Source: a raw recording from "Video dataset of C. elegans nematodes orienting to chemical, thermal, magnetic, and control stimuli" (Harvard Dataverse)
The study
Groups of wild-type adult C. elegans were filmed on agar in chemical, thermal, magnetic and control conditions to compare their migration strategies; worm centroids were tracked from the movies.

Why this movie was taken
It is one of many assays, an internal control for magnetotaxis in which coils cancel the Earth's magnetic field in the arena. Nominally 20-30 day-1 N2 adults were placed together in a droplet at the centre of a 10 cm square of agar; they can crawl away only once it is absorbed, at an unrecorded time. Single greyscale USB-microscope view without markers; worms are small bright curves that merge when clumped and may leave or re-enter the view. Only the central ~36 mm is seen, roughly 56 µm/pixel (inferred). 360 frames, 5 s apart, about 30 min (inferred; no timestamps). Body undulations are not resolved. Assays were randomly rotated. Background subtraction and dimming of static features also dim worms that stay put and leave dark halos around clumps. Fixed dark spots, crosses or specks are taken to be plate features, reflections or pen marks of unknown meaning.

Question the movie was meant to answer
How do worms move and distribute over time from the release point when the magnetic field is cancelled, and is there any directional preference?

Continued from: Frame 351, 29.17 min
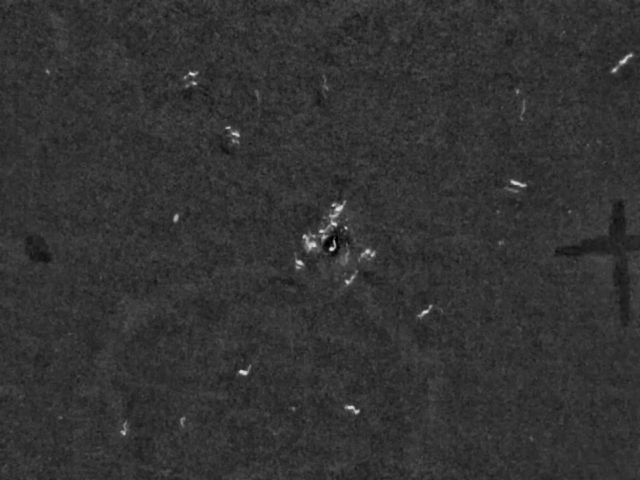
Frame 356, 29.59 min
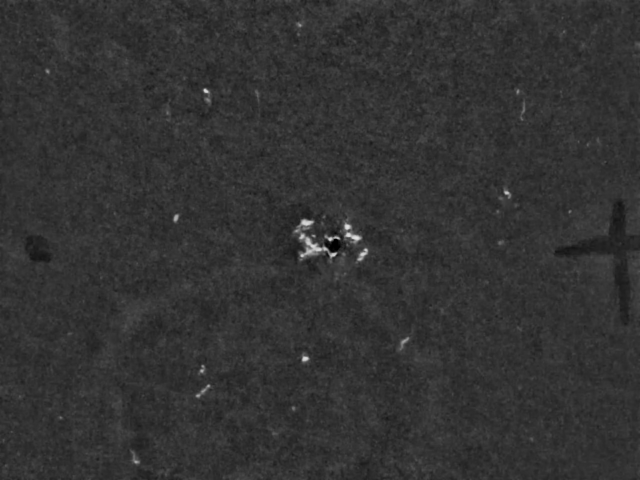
The release group gains worms instead of losing them, probably because crawlers turn back as well as being weakly held by leftover moisture. The outer strand folds inward by 29.3 min, worms just outside close up to the edge, and nobody clearly escapes. By 29.6 min the group is a broken ring about 4 mm across, with bodies along the dark patch's rim. Earlier crossings argue that the patch is no barrier.

On open agar, one worm returns from about 9 to 6.5 mm at roughly 0.15 mm/s. Two others, one heading inward and one outward, meet near 29.5 min, then apparently pass each other. They do not stick, consistent with N2's weak aggregation and suggesting that contact alone does not hold worms on drained agar. Another advances about 1.4 mm, then backs off on a new heading, probably a reversal and turn, while one circles the group at constant distance.

One worm runs outward near 0.15 mm/s and another leaves the view, but inward, outward and sideways headings still coexist, so no preference emerges.

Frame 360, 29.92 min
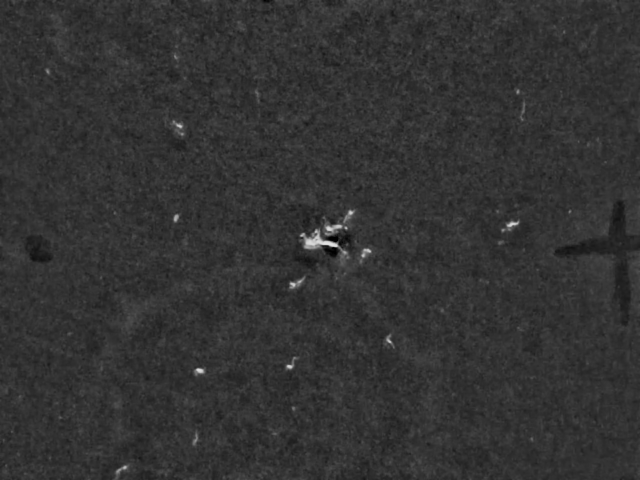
The population ends the movie only partly dispersed: free worms crawl well, but the release group is contracting again. Its broken ring closes by 29.9 min into a mass on one flank, with a bright strand of bodies lying across the dark patch. Leftover moisture or inward turning could each do this. One worm escapes the ring at about 0.2 mm/s, curves sideways and slows roughly 3 mm out; another sits just clear.

Reversals still cost free worms much of their travel. Two crawl about 1 mm inward and then back out, ending near where they started. A faint worm brightens while barely moving, probably because its posture catches the light differently, so brightness is no guide to activity. The pair that met earlier have separated, again arguing against contact holding worms.

One worm runs outward at about 0.13 mm/s, another speeds up outward, and a third leaves the view elsewhere. With late, piecemeal release and divergent headings, this assay shows no clear directional preference, though so few worms cannot exclude a weak one.

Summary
Each adult crawls by bending its body against the agar, while neural circuits set reversals, turns and pauses. Dispersal therefore needs both physical grip and sustained outward runs. For about 13 min the worms stayed at the release point: from 1.8 min single bodies stood clear at times, but none beyond about 2 mm, and the group repeatedly stretched and rounded up. Capillary hold by leftover liquid probably explains this, although the liquid was not seen directly. The first clear escapers appeared at 13.0-13.75 min. One crawled at about 0.2 mm/s, so vigorous movement was possible once a worm was free; the other got nearly 5 mm out, turned round and crawled back in by 14.7 min. Release then became piecemeal: about four worms or small groups lay outside at 18.75 min and about ten at 20.75 min. From 21 to 30 min the group split, rejoined and opened into strands, while free worms ran, looped, reversed and paused, as in local search. At 29.92 min a core still remained, with about nine worms clear of it.

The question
The movie answers this partly. Movement over time is clear: long retention (0.00 min), piecemeal release (18.75 min), then incomplete dispersal with much turning back (25.42-29.92 min). A core also lasts to the end in three other control assays, so retention is not peculiar to this plate. Direction is not settled. Of 17 outward passages through a circle 8 mm from the release point, 12 fall in one half of the arena, but that half was picked after the fact and the overall lean (mean vector 0.29) is what chance gives about one time in four. Some passages may be repeat trips by one worm. Individual worms can hold a course without any external cue (PMC3818405), so a long run is not evidence of a magnetic or other cue. I see no clear preference, and a weak bias cannot be excluded. Late release, lost identities and exits from view limit the test; many rotated assays must be pooled. Whether worms sense the field at all is disputed (PMC4525075, PMC5898909), and this control alone cannot say.

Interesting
1. Worms kept returning to the release point after others had escaped (14-30 min). Some clearly crawled back across open agar (14.25-14.67 and 29.0-29.17 min), so turning back contributes; residual moisture, or attraction to neighbours or their traces, could add to it. I am confident of the regathering and of some active returns, unsure of the shares. Imaging the liquid film, varying droplet volume and releasing single worms would separate these.

2. Neighbours on the same agar ran, paused or reversed simultaneously (25.42-27.42 min). Internal states that switch independently could explain this, as could differences in time since release, or turns that simply occur at random at a slowly falling rate (PMC12310198). I am fairly confident of the mixture, less of the cause. Higher-resolution posture tracking of isolated worms would test it.

3. Worms escaped at least 15 min apart, so they may begin crawling at different stages of the shift from local to wide-ranging search. This is speculative: only about half of tracked worms show a single clear shift (PMC12310198), and the movie cannot separate time off food from time on agar. Holding worms in droplets for set times, with matched time off food, then scoring turns would test it.

